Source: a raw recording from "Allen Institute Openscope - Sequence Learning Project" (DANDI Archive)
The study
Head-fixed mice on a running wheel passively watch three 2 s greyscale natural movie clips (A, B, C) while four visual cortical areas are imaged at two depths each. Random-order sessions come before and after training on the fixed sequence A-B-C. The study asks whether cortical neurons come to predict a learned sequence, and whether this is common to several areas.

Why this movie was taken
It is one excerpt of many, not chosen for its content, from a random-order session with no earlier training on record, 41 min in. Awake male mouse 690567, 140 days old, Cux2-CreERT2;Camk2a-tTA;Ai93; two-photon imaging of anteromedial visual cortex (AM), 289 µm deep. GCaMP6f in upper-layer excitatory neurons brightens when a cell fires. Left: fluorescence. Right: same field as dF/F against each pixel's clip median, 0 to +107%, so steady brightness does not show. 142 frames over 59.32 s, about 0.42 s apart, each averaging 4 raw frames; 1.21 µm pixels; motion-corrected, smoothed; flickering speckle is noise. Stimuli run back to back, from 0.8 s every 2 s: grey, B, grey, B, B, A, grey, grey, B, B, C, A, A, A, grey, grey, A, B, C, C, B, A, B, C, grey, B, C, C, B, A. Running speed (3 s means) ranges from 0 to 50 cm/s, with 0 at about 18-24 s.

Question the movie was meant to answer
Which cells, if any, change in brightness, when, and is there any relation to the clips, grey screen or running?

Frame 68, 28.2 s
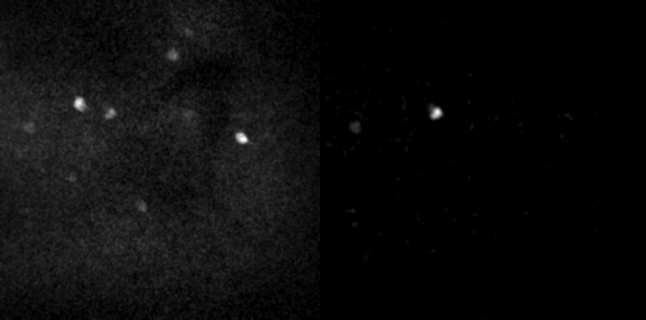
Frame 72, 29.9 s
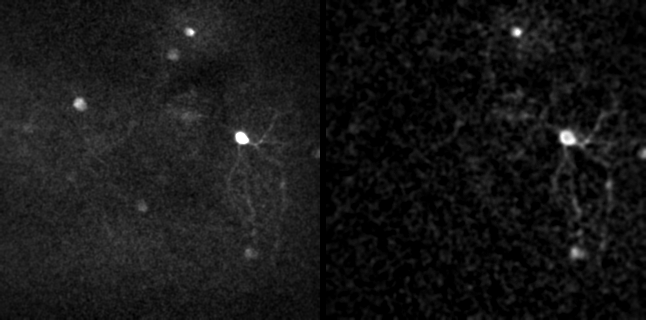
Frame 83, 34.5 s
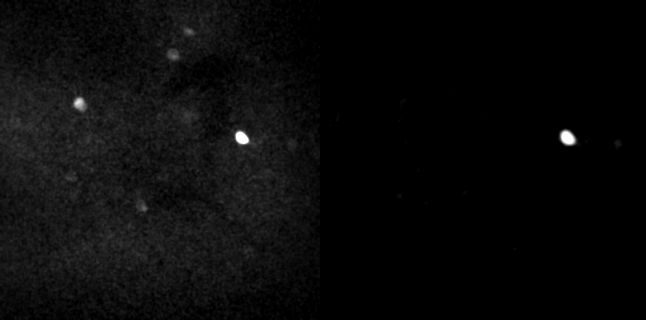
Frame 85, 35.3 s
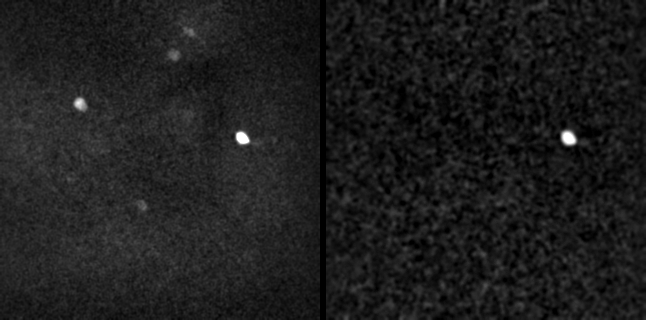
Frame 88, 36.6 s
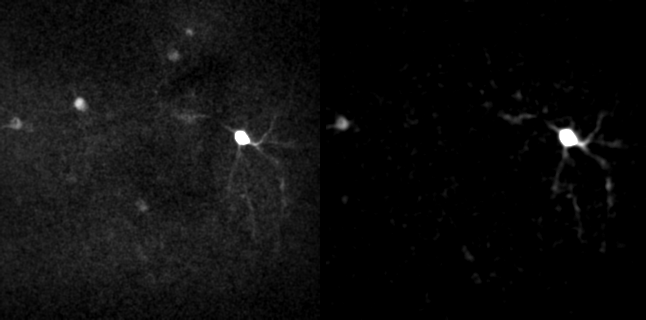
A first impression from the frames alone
One neuron answers all six presentations of clip C, usually late in the clip, and nothing else. The notes record rises at 22.7, 38.7, 40.0, 47.5, 54.7 and 56.4 s, one per C, with none in A, B or grey. The sheets show it at 38.7, 40.4 and 55.5 s. It fires with the wheel still or nearly still as well as during running, and whatever clip preceded C. A 6/6 record in sparse AM cells before any training suggests selectivity for a feature or moment of C. The signal is weak, so its amplitude is uncertain.

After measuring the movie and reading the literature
One neuron fires to film clip C only
In one minute of recording, a single dim nerve cell in a mouse's higher visual cortex lit up at all six showings of one short film clip and at none of the 23 other clips or grey screens scored, which is a clean example of a film-tuned cell of a kind already well known.

Some tests the reader's interpretation needs could not be run. C was never shown after A or grey in this minute, and the clip pixels, eye position and full session were not available. What drives the cell, and whether context matters, is therefore untested.

What is seen is clear. A dim, soma-sized neuron near the lower right corner of this AM field brightened at six of six presentations of clip C and at none of 23 presentations of A, B or grey. Chosen from 61 active sites on three presentations of C and tested on the other three, it was perfect in both directions and the only such site. In shuffled stimulus orders any site was perfect for any stimulus in 1 of 3,000.

The main worry was the background, which follows the clips across the whole field. Its size is nearly the same in bright tissue, dim tissue and a vessel, suggesting screen light or a detector effect (cause inferred). It falls late in C, when this cell rises. Subtracting it leaves 6/6; leaving it in lowers the separation to AUC 0.94. Motion is at most 0.35 pixel, and the cell fired with the wheel still as well as at speed. Four-frame averaging and 8-bit scaling blur timing to 0.42 s but do not explain a response at one spot to one clip. Excerpting matters more: six trials from one minute cannot establish the cell's reliability over a session.

Two parts of the account need correcting. C followed B four times and C twice, so the claim that the preceding clip does not matter is unsupported. Timing is middle to late: three of four C not preceded by C begin at about 1.2 s or later, one by 0.9 s. One B before any C also showed a small rise of 1.5-2 SD.

The best explanation is an ordinary movie-tuned excitatory cell. Sites selective at AUC 0.95 or more occurred in four of four other random-order movies, one in AM and three in LM, and three of the four had a perfect C site by AUC. The nearest paper opened, PMC10619982, reports 97% of AM-PM units tuned to movie segments, in stillness and in running. Nothing new in kind remains.

Against persistence, the same plane four days later, in training, had no such site, and this cell's mapped position showed about 7% of its amplitude. All seven other sites compared were weaker too, and alignment was imperfect. Depth, activity level or known drift could each explain that, so I claim no learned change. The record reports no such result and no source paper was found.

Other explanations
(a) Screen-locked background (<1%). It is large, but the slope is nearly equal in dim, bright and vessel pixels (0.95-1.02), it falls late in C while the cell rises, and no random site shows the effect. Equal slopes suggest stray monitor light or a detector offset (inferred).
(b) Motion, edge or display floor (<1%). Shifts SD 0.12 px, maximum 0.35 px, correlation 0.12. Floor clipping affects 1.4% of ROI and 4.5% of ring pixels; AUC is also 1.00 in plain 8-bit values.
(c) Running or arousal (1-2%). Correlation -0.29 and responses at speed 0 and running; pupil not available.
(d) Chance pick (1-2%). Family-wise shuffle 1/3,000, bound about 0.014, split-half held.
(e) Context or transition, C only after B or C (about 5%). Not excluded. Against: the two C after C scored high (8.5 and 10.5 SD, though residual calcium may add), and B alone gave no clear response.
(f) Glow from the large bright neuron (<1%). Correlation 0.02; at 29.5-36.5 s the large neuron is far above its median and this cell flat, and at 53.5-57 s the reverse.
(g) Crosstalk from another simultaneously imaged plane (1-2%, untestable here). It would change where the cell lies, not its clip preference.

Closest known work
Nearest, PMC10619982 (opened, passages read): Neuropixels during a repeated natural movie; 97.1% of AM-PM cells movie-tuned, about 6.3 movie-fields per AM-PM cell, tuning intact in immobility and running. It cites about 40% for earlier calcium imaging (de Vries et al. 2020, not opened). Same: AM, passive mice, segment-locked firing not requiring running. Differs: spikes, one repeated movie rather than three interleaved 2 s clips. Left as new: nothing in kind, only another example.
PMC8397750 (opened, passages read): V1 layer 2/3 calcium responses to movies are sparse, timed episodes, stable in time and unstable in gain across weeks. Differs: V1.
PMC8397766 (opened, passages read): V1 movie responses drift, with gain and loss of response peaks across sessions. A possible parallel to the weak training-day signal, which may equally be focus.
PMC7366664 (not opened, abstract only): higher visual area responses during natural movies.

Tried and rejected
Local and whole-field background subtraction, four ROI radii, two offsets, random sites, shifts, motion and running correlations, crude deconvolution; split-half, label shuffles, 8-bit and right-panel repeats, large-neuron glow. Positive control: the same scan recovered a visible bright cell (x 188, y 31) preferring grey (AUC 0.99, 7/7, but also 4/22 others) and a B site (6/10, 0/19). Learned change in the training movie: rejected as a claim. Corner registration was 0.83 at +5,+10 px, but the cell's trace peaks at about 3 SD and the footprint fitted best at dx 5, not 10.

